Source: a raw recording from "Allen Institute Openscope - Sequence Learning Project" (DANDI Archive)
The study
Head-fixed mice on a running wheel passively watch three 2 s greyscale natural movie clips (A, B, C) while a multi-plane two-photon microscope images four visual cortical areas at two depths each. Random-order sessions come before and after training in the fixed order A-B-C. The study asks whether cortical neurons come to predict a learned sequence, and whether this is common to several areas.

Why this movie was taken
It is one of many recordings, not chosen for what it shows. It covers A-B-C repeats 82-92 of 500, 8 min into a session with no earlier training on record. Mouse 686385 (female, 158 days, Cux2-CreERT2;Camk2a-tTA;Ai93) is awake; recorded running speed is 0 throughout. The plane is in lateromedial visual cortex (LM), 260 µm deep. GCaMP6f in upper-layer excitatory neurons brightens when a cell fires. Left: fluorescence. Right: same field as dF/F against each pixel's clip median, 0% (black) to +47% (white), so decreases are not shown; flickering speckle is noise. Each frame averages 4 raw frames (about 0.42 s apart); both panels are smoothed. Pixels 1.15 µm; each panel about 370 µm wide. Clips run back to back: A at -1.2 s, B at 0.8 s, C at 2.8 s, A at 4.8 s, and so on every 2 s. The stimulus is not visible.

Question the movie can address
Which cells, if any, change in brightness, when, and does this bear any relation to the clips?

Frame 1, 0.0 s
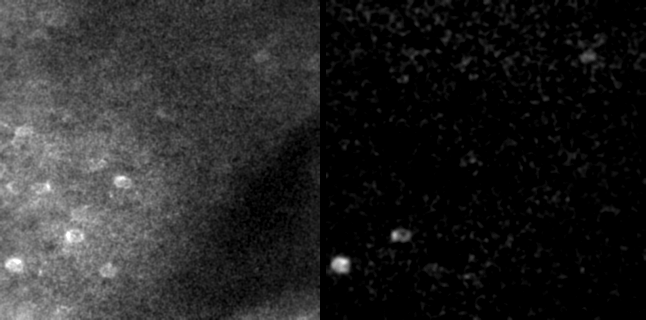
These are upper-layer excitatory neurons of LM, a higher visual area that receives strong input from V1 and exchanges feedback with it. When such a cell fires, calcium enters through voltage-gated channels, GCaMP6f binds it and brightens within tens to hundreds of milliseconds, then fades over several hundred more, so each flash is a smoothed trace of recent spikes. Several somata appear as rings because the indicator fills the cytoplasm and is largely excluded from the nucleus. The wide dark band with few visible cells is probably the shadow of a surface blood vessel, so silence there cannot be judged.

The mouse is awake and still, 1.2 s into clip A. Activity is sparse, as is usual in layer 2/3: one neuron at the edge of the labelled cluster is well above its own median, and a ring-shaped neighbour about 70 µm away is raised more weakly. A faint rise in an isolated cell far from them is less certain. Another soma in the cluster is just as bright in raw fluorescence yet shows no dF/F rise, so its brightness reflects its usual level rather than a new burst.

Whether the two active cells are driven by clip A or fire spontaneously cannot be told from one moment; the test is whether they return on later A presentations. No earlier training session is on record, so any locking would most simply reflect visual tuning, but about 80 A-B-C repeats have already been shown today, so early learning of the order is not excluded.

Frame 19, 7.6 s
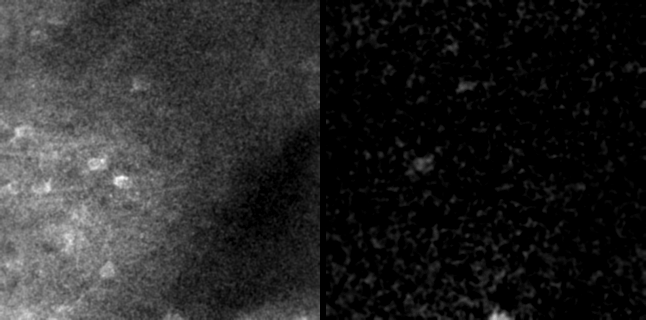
Firing passes from one small set of LM neurons to another, with little overlap, as expected for sparse layer 2/3 coding. The ring-shaped cell, weakly raised in clip A and early B, reaches the top of the dF/F scale by 1.3 s into B and stays there until C begins, probably a sustained burst of spikes, then is back near baseline by 1.0 s into C. At that moment two neighbours in the cluster brighten, and one stays raised into the next A. At 1.5 s into that A, a neuron at the field edge lights up together with thin branches reaching about 100 µm. These are probably its dendrites, loaded with calcium by back-propagating spikes, and they fade within 0.42 s. Now, 0.8 s into B, only a few cells are raised, the clearest at the field border.

Neither cell active in the first A is raised 1.5 s into the second. The edge neuron rises weakly 0.4 s later but the ring cell does not, so neither shows reliable A locking so far. The ring cell's burst in B is untested: the matching window is about 8.1 to 9.0 s.

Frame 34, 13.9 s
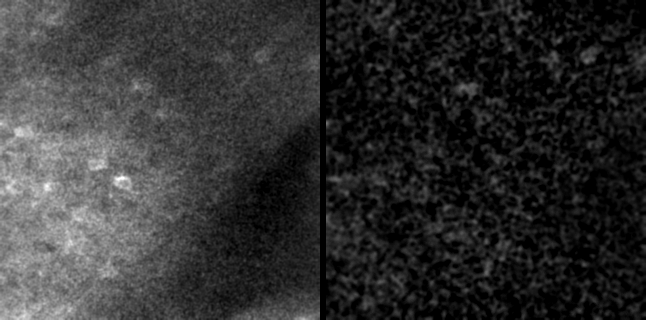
LM activity stays sparse and keeps changing hands, with different neurons firing one or two at a time. The ring cell is only modestly raised 1.2 s into B and back to baseline by 1.6 s, so its burst in the previous B did not recur at that strength. At 1.2 s the edge neuron from the first A and the border cell are the strongest, the latter near the top of the dF/F scale; both fall sharply within 0.42 s.

In C, a corner neuron brightens strongly and a cluster cell moderately at 0.9 s. That cluster cell also rose 1.0 s into the previous C, so it is a weak candidate for C tuning. Its neighbour is already raised 1.7 s into C and stays up as A begins, so it probably fired late in C. The strongest event comes 1.8 s into A, when an edge soma and a short process saturate, probably during a burst; both have faded by 13.9 s. This is the cell that stayed raised from the first C into A. The neuron that lit up with its branches late in the last A lies about 75 µm away, so these are two different cells.

An isolated cell is faintly raised about 1 s into all three Bs so far, more weakly each time, a weak candidate for B tuning. Its latest rise coincides with a field-wide lift, which could be neuropil activity.

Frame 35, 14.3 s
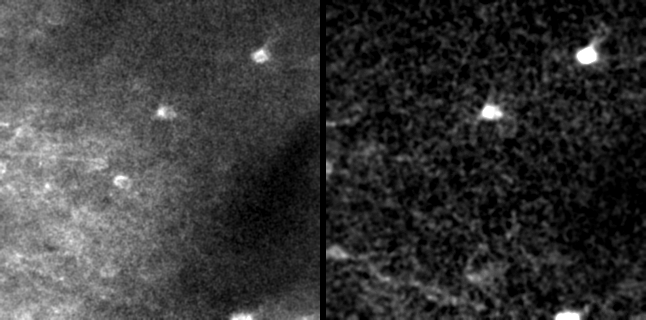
At least three well-separated LM neurons jump together from at most a faint rise to the top of the dF/F scale, 1.5 s into B, unlike the earlier one- or two-cell firing. Two somata almost 130 µm apart saturate with short processes attached, as does another cut off by the field border. Synchronous bursts would explain this, with calcium from back-propagating spikes filling the proximal dendrites. Thin neurites light up across the cluster at the same moment and the cluster brightens by about 2%, so other dendrites and neuropil are probably active too.

A brief axial movement of the brain could mimic such a one-frame event, even without running, but the tissue argues against a large one. The field does not slip sideways by as much as 0.4 µm, and the fine pattern of the inactive cluster tissue is unchanged, whereas a depth change that brought new somata into view should have replaced part of it. Gradual decay would add support for calcium.

None of these three cells was raised at 8.4 s, late in the previous B, so reliable B locking is not supported.

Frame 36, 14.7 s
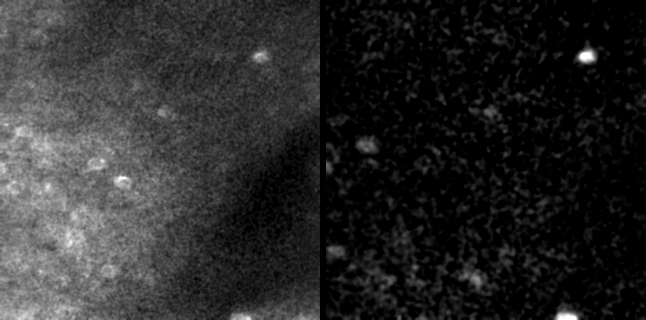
The synchronous neurons now part company, each losing its signal at its own rate, which fits separate bursts better than a shared movement of the brain. The upper soma keeps about half its rise, with a smaller saturated core and a mostly lost process, as expected if somatic calcium is decaying after real spikes. The middle soma falls from saturation to a faint rise and loses its processes; that is fast, but GCaMP6f can lose most of its signal in 0.42 s after a brief burst, so it does not rule out spiking. The border soma stays saturated, but being cut off makes it harder to judge.

The thin neurites vanish together, as expected of fine dendrites, whose small volume and large membrane area let calcium clear quickly. The fine pattern of the inactive cluster tissue is the same as before and during the event, so the return of an old focal plane is not needed to explain the loss.

A cluster cell and a soma at the cluster's lower margin are weakly raised. At 1.9 s into B, just before C, B locking remains unsupported.

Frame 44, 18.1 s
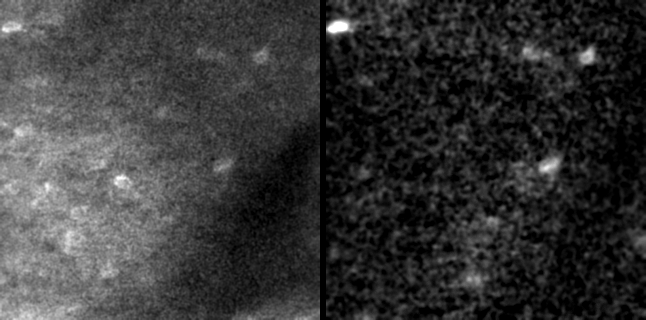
LM firing again moves to new neurons, with a quiet gap between. The upper soma fades from saturated to faint by 1.2 s into C, the course expected of GCaMP6f calcium decaying after real spikes. The middle soma, faint at the end of B, climbs again in steps and saturates 1.2 s into C, together with another soma about 145 µm away, while the view stays put, so both probably burst. Both fall sharply within 0.42 s, so the middle soma's earlier rapid fall is no evidence against spiking. A soma at the cluster's lower margin, weakly raised late in B, nears the top of the scale 0.7 s into C and then decays.

As A starts the field is almost silent. A border soma saturates 0.9 s into A. At 1.3 s the corner neuron seen in the earlier C saturates, an elongated cell beside the vessel shadow brightens, and the upper soma rises again. The cluster lifts by about 3% at the same time without its pattern changing, probably neuropil activity, so the weakest rises are uncertain. The upper soma's bright moments, late B and mid-A, and the corner neuron's, C and then A, do not suggest locking to one clip.

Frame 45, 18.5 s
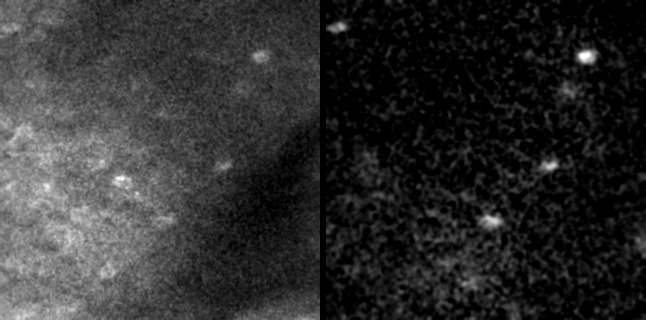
The upper soma probably keeps firing late in clip A: it climbs from a moderate rise to near the top of the dF/F scale while the field-wide lift recedes around it, so that lift alone cannot explain its signal. A neuron at the margin of the labelled cluster joins it, going from faint to clearly raised within 0.42 s. Meanwhile the corner soma drops from saturation to a moderate rise, as calcium clearance after a burst would produce, and the elongated cell by the vessel shadow weakens only slightly.

These cells move in opposite directions within one 0.42 s step, and the inactive tissue of the cluster keeps its fine pattern, so separate firing explains the changes better than a focus shift.

At 1.7 s into A, the upper soma's strong signal has only a faint match in the first A, at 1.2 s, and none reported in the others, so A locking remains unsupported.

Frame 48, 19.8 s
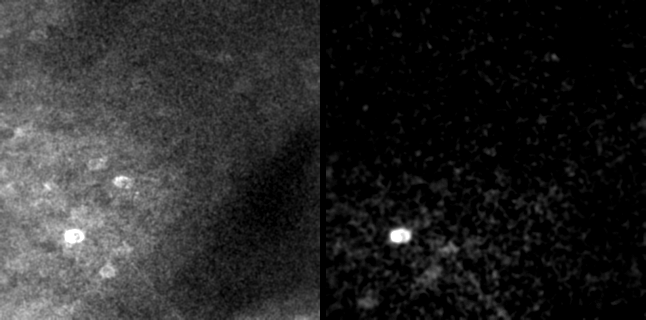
The ring cell very probably fires a second strong burst midway through clip B: its soma goes from a faint dF/F rise at 19.3 s to saturation 0.42 s later. By position it is the same neuron that burst in the first B. Its cytoplasm brightens around a still dimmer nucleus, while neighbouring rings and the constantly bright ring keep their look, so calcium entry explains this better than a focus change.

Most cells raised late in A fade by 0.1 s into B. The upper soma drops from near saturation to faint within 0.42 s, somewhat faster than its earlier decay by about half per step, as could happen after a short burst. Two somata near it then brighten moderately and vanish by 19.8 s, probably brief firing. The view does not shift during these changes.

The timing is close to the first B, when the ring cell was climbing at 0.9 s and saturated from 1.3 s. But it was only modestly raised in the second B and not in the third, so B tuning is a candidate, not established.

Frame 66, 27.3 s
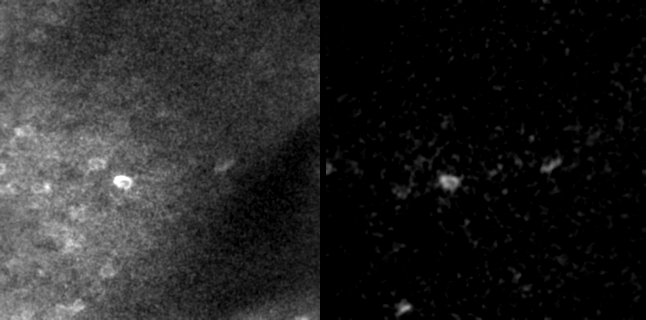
The ring cell's B burst ends, and a new burst in A undoes its B candidacy. Its soma falls from near saturation to a faint rise by 0.2 s into C, as expected of clearing calcium, but it saturates again 1.2 s into A. A soma at the cluster's lower margin is strongly raised late in B, as it was at 8.4 and 14.3 s, yet it stays silent late in the next B. By 1.5 s into C, a border soma saturates with a thin process reaching about 100 µm into the field, probably a dendrite loaded by back-propagating spikes; both have faded by 0.7 s into A.

The elongated cell by the vessel shadow saturates 1.6 s into A, echoing its rise late in the previous A, and stays moderately raised into B. A soma above the cluster rises moderately as B starts. At 0.4 s into B, a soma beside the constantly bright ring saturates, then decays in steps, probably a burst. At 1.3 s another brightens about 12 µm from the ring cell, so it is probably a neighbour.

The constantly bright ring rises late in C at 22.7 s. It then saturates 0.1 s into the next C and is already declining now, so this cell probably fired around the B-C boundary, on top of its high baseline. Clip locking remains unsupported.

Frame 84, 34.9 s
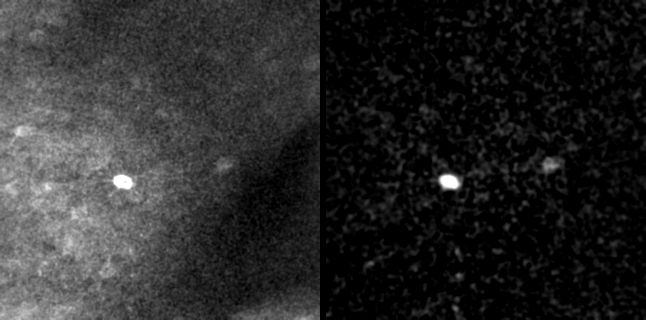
The constantly bright ring-shaped neuron gives a repeat worth testing against the clips. It was raised 1.9 s into C at 22.7 s. In the next C it dips at 0.9 s, climbs again at 1.4 to 1.8 s, and is back at its usual level 0.2 s into A. In this C it saturates at 0.4 s, falls close to its usual level by 1.2 s, and reaches the top of the dF/F scale again now, as A starts. The calcium probably reflects firing late in C, although each frame pools 0.42 s, so a very fast A response is possible. The fine pattern of the cluster is unchanged, so focus does not explain the peak.

The elongated cell by the vessel shadow also rises early in both Cs, saturating 0.4 to 0.8 s into this one. But it was nearly as strong 0.7 s into B and has also risen around late A, so its timing is loose. Neither cell was raised late in the first Cs, so chance remains possible.

Between these episodes the ring cell near it fires 1.0 s into A. The soma above the cluster and another about 145 µm away then brighten around the A-B boundary; the first had also risen at the previous B onset. Both are weak and streaked late in B, which makes that late signal less secure.

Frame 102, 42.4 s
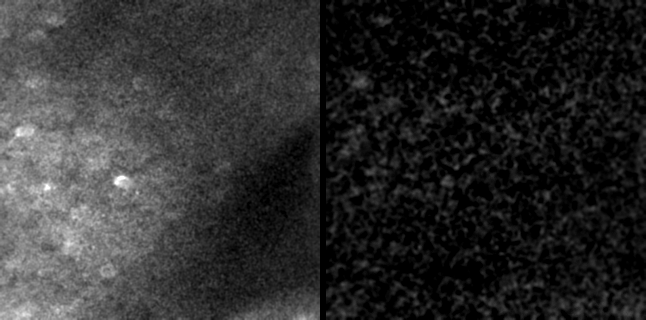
The C-late candidate in the constantly bright ring-shaped neuron weakens. Apart from a brief dip it stays saturated until 1.3 s into A, longer than after the previous C, so it probably went on firing into A. It is back to its usual level 0.6 s into B. In the next C it rises only moderately, 0.3 s in, and is faintly raised from late C to 0.4 s into A, so its late-C peak did not recur. A further moderate rise 1.2 s into A also argues against tuning to C alone.

The elongated cell by the vessel shadow is raised in a third consecutive C, moderately at 1.1 s, then saturates 0.4 s into A and is gone now, 1.6 s into A. It also saturated 0.5 s into the previous A, so it is not tied to C. Two other somata rise moderately with it. A third, above the vessel shadow, then saturates 0.8 s into A while a soma beside the ring cell brightens strongly. All have faded, leaving LM nearly silent.

The soma above the cluster again rises moderately as B starts, 0.2 to 0.6 s in at 37.0 s. This is its third consecutive B onset, so it becomes a better candidate for clip timing than either cell above.

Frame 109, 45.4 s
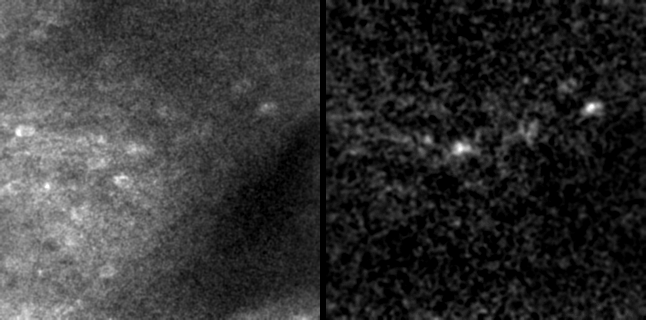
LM goes from silence at B onset to several cells firing in a staggered order through clip B. By 0.5 s in, the soma above the cluster and the neuron at the cluster margin begin to rise. By 0.9 s the middle soma and another, about 120 µm apart, have joined; these two saturate from 1.3 s, while the first fades by 1.7 s. The middle soma then drops to a moderate rise by 0.2 s into C, while its partner declines gradually and is still raised now, as expected of clearing calcium. A neighbour about 40 µm from that partner strengthens as it starts to fall, then is faint itself by now. These opposite trends, with the cluster keeping its pattern, favour separate firing over a focus change.

That neighbour was already rising late in B, so it is not a C response. A cluster soma newly bright 0.6 s into C is less secure, because it is crossed by streaks along the scan lines.

Firing throughout B could be visually driven. The soma above the cluster is the same cell that rose around the last three B onsets, making four in a row, though somewhat later this time. The middle soma also fired late in B at 14.3 s but not in the Bs between. B timing therefore has support in one cell only.

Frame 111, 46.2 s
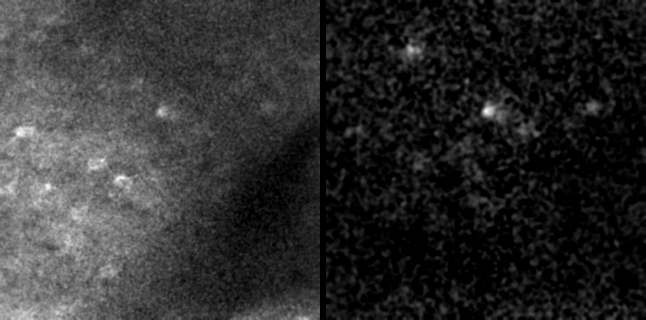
LM firing passes to another pair of neurons while the cells active from B into C fall silent. The middle soma's partner, which had been declining since late B, goes from clearly raised to faint in steps between 0.6 and 1.4 s into C, a course consistent with clearing calcium. A soma between the cluster and the vessel shadow rises moderately at 1.0 s and is already fading. It lies about 45 µm from the elongated cell, which stays dark, so the elongated cell's run of three Cs ends here.

By 1.4 s, two somata about 115 µm apart have risen within 0.42 s, one to near the top of the dF/F scale, the other moderately. The brighter is the middle soma, which had fallen close to baseline, so a second burst is likely; the inactive tissue of the cluster keeps its fine pattern.

The suspect cluster soma vanishes within 0.42 s as the streaks weaken, so its rise remains doubtful. The middle soma also saturated 1.2 s into an earlier C, but it has fired late in B as well, so C locking remains unsupported.

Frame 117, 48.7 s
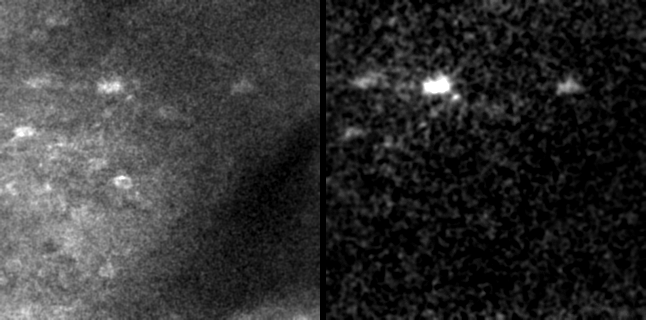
LM falls nearly silent through most of clip A, then the neuron above the labelled cluster brightens abruptly at the A-B boundary. The two neurons that rose late in C do not last: the moderate one is gone within 0.42 s, and the middle soma drops to faint, partly recovers 0.3 s into A, disappears by 1.1 s and returns weakly at 1.5 s, perhaps a few scattered spikes.

In a frame starting 1.9 s into A, the upper neuron goes from no visible rise to saturation, with a small spot beside it that may be a process. Somata about 85 and 145 µm to either side rise moderately with it, as they did at 30.7 s. All three lie along the same scan rows and look stretched. But the field does not shift and the tissue between them along those rows does not clearly brighten, so co-firing is more likely than movement.

This is the fifth repeat in a row in which the upper neuron rises within about half a second of the A-B boundary (24.8, 30.7, 37.0, 43.3 and 48.7 s). That gives locking to this point of the sequence its first real support. Each frame pools 0.42 s, so firing late in A and a fast response to B cannot be separated. Gradual decay into B would confirm a burst.

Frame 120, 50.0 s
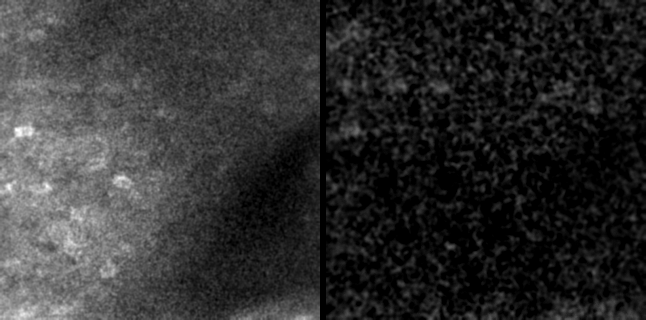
The upper neuron probably did burst around the A-B boundary, because its signal decays in steps rather than vanishing. Its soma goes from saturation to a smaller bright core 0.4 s into B, is only moderately raised at 0.8 s and is barely above noise now, 1.2 s in. Calcium clearance and unbinding from GCaMP6f would give this course, and the constantly bright ring stays recognisable throughout. This meets the gradual-decay test I set.

Its companions fade faster: one flanking soma and the small spot are gone within 0.42 s, and the other soma is only faint. Weaker firing would do this, since a smaller calcium rise reaches the noise level sooner, so their synchrony with the upper neuron is plausible but less secure.

LM is otherwise nearly silent through the first 1.2 s of B, so the wider staggered firing that had begun by this point in the previous B has not recurred. The upper neuron itself has, which makes it a more reliable follower of the sequence than the cells that fired with it then.

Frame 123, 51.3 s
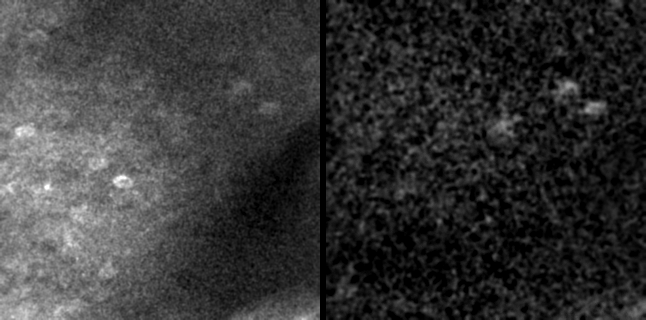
One LM neuron above the vessel shadow probably bursts late in clip B; it is the flanking soma that rose about 145 µm from the upper neuron at 48.7 s. It saturates 1.6 s into B, stays so as C begins, and is only moderately raised now, 0.5 s into C, as expected of clearing calcium. Faint thin processes appear around it at onset, perhaps dendrites loaded by back-propagating spikes. The opposite flanking soma, about 230 µm away, flashes with it but is nearly gone within 0.42 s, probably after briefer firing.

As the first soma fades, a neighbour about 40 µm away rises moderately. These are the same two neighbours that fired around the end of the previous B, but in reverse order: then the neighbour led and this cell followed. A fixed firing sequence is therefore not supported. Late-B firing has now occurred twice running in this cell, but it also saturated 0.8 s into A at 41.6 s, so its timing is loose.

The constantly bright ring rises weakly in the frame at C onset and does not persist; with 0.42 s pooled, it cannot be assigned to either clip. A diffuse patch nearer the cluster may be neuropil or an out-of-focus cell.

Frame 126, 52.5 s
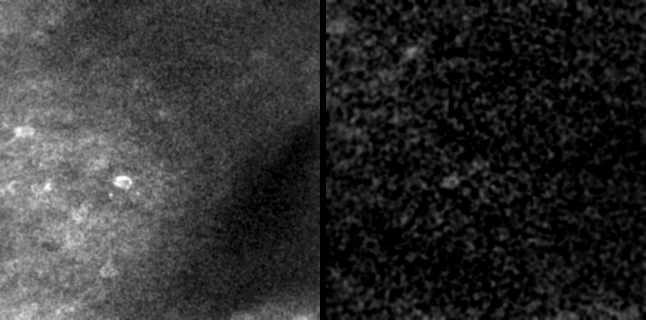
LM sinks back towards silence as clip C proceeds. The two neighbours above the vessel shadow and the diffuse patch all drop from moderate to at most noise level between 0.5 and 0.9 s into C. The first neuron had already been declining, so calcium clearance could finish its fall. The cluster dims by about 2% over the same step without shifting, so a fall in neuropil activity probably contributes to the shared loss. The second neighbour's rise was therefore brief and weak, and it ends earlier than in the previous C.

Another soma, well above the cluster, rises weakly to moderately at 0.9 s and lingers faintly to 1.7 s, consistent with a few spikes. It is the moderate riser of the previous C, at 1.4 s. Two Cs running make it a weak candidate, with no such rise in the earlier Cs.

The constantly bright ring is weakly raised at 1.3 and 1.7 s into C and looks fuller in raw fluorescence, so it may be firing modestly. This is far below its earlier saturated late-C peak and only weakly revives that candidate.

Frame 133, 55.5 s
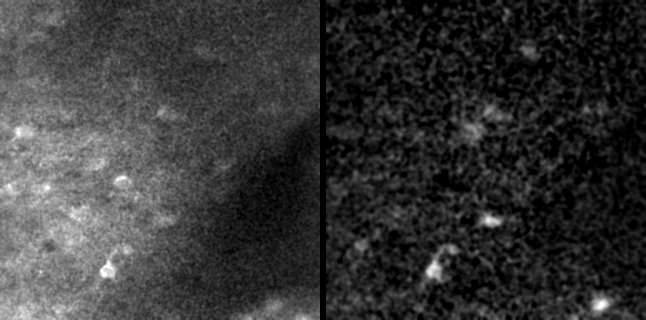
One cluster neuron almost certainly fires a brief burst early in clip A. Its soma goes from no clear rise to saturation 0.6 s in, drops to moderate within 0.42 s and is gone by 1.4 s. Nearby rings keep their look, so calcium entry and clearance explain this better than focus.

Firing then spreads to scattered cells. Around the A-B boundary the neuron at the cluster margin, another cell beyond the vessel shadow and a weaker one above begin to rise. The first two strengthen through 0.7 s into B; their onset frame straddles the boundary, so late-A firing and a fast B response cannot be separated. The margin neuron also rose late in A at 18.5 s and early in B at 43.3 s, but it missed most repeats between.

A previously visible cluster soma now brightens with a hooked process, probably a loaded dendrite. The hook ends where the early-A cell sits, so that neighbour may contribute. The cluster keeps its fine pattern, so these changes do not look like a focus shift. The upper neuron stays dark at this A-B boundary, ending its run of five, so its response is not obligatory.

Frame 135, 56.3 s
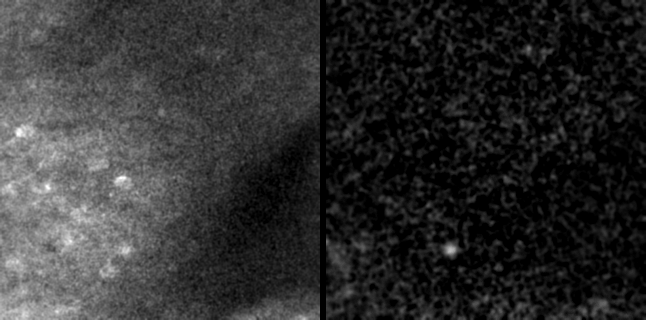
Firing passes between two neighbouring cluster neurons, then LM quietens. By 1.1 s into B the hooked soma has fallen from strongly raised to faint and lost its process. The neighbour about 30 µm away, at the hook's tip, nears the top of the dF/F scale over the same 0.42 s, then declines to moderate by 1.5 s. Opposite trends so close together, while the bright ring keeps its look at the handover, favour a burst and calcium clearance in the neighbour over focus change. The hook's tip was therefore probably this soma starting to rise, not only dendrite.

Its position matches the early-A cell, so that neuron has burst twice about 2.5 s apart, in A and then B, which argues against tuning to A alone.

The margin neuron vanishes within 0.42 s, while the soma beyond the vessel shadow fades to faint and then near noise. Clearing calcium could explain both; the cluster is also about 3% darker by the end, so falling neuropil activity may add to the later drop. B locking of these cells remains unsupported.

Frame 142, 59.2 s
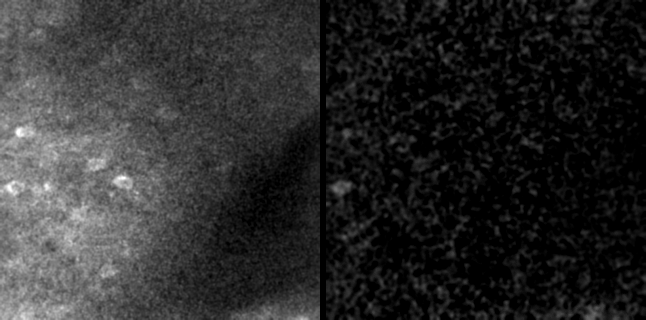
The neuron at the cluster margin, towards the vessel shadow, very probably bursts around the B-C boundary. Its soma goes from no visible rise 1.9 s into B to saturation 0.3 s into C, with a process running about 60 µm toward the constantly bright ring, probably a dendrite loaded by back-propagating spikes. By 1.2 s into C it is barely raised. Cluster rings look similarly sharp at 1.6 s, yet this cell stays dark, so calcium explains the flash better than focus.

This is the same cell that rose from the A-B boundary into B about two seconds earlier, and about 90 µm from the elongated cell, so it says nothing about the elongated cell's C candidacy. A very fast C response is possible, but late-B firing fits too, and its earlier firing near A-B transitions argues against tuning to C alone.

The cluster neighbour's B burst is over by 1.9 s into B. Two distant somata rise weakly late in C and fade within 0.42 s. An edge cell, the one that saturated late in A at 12.6 s, then brightens strongly in the frame at A onset and is already fading at 0.4 s. It also rose across the first C-A boundary, but with 0.42 s pooled per frame, late-C firing and a fast A response cannot be separated.

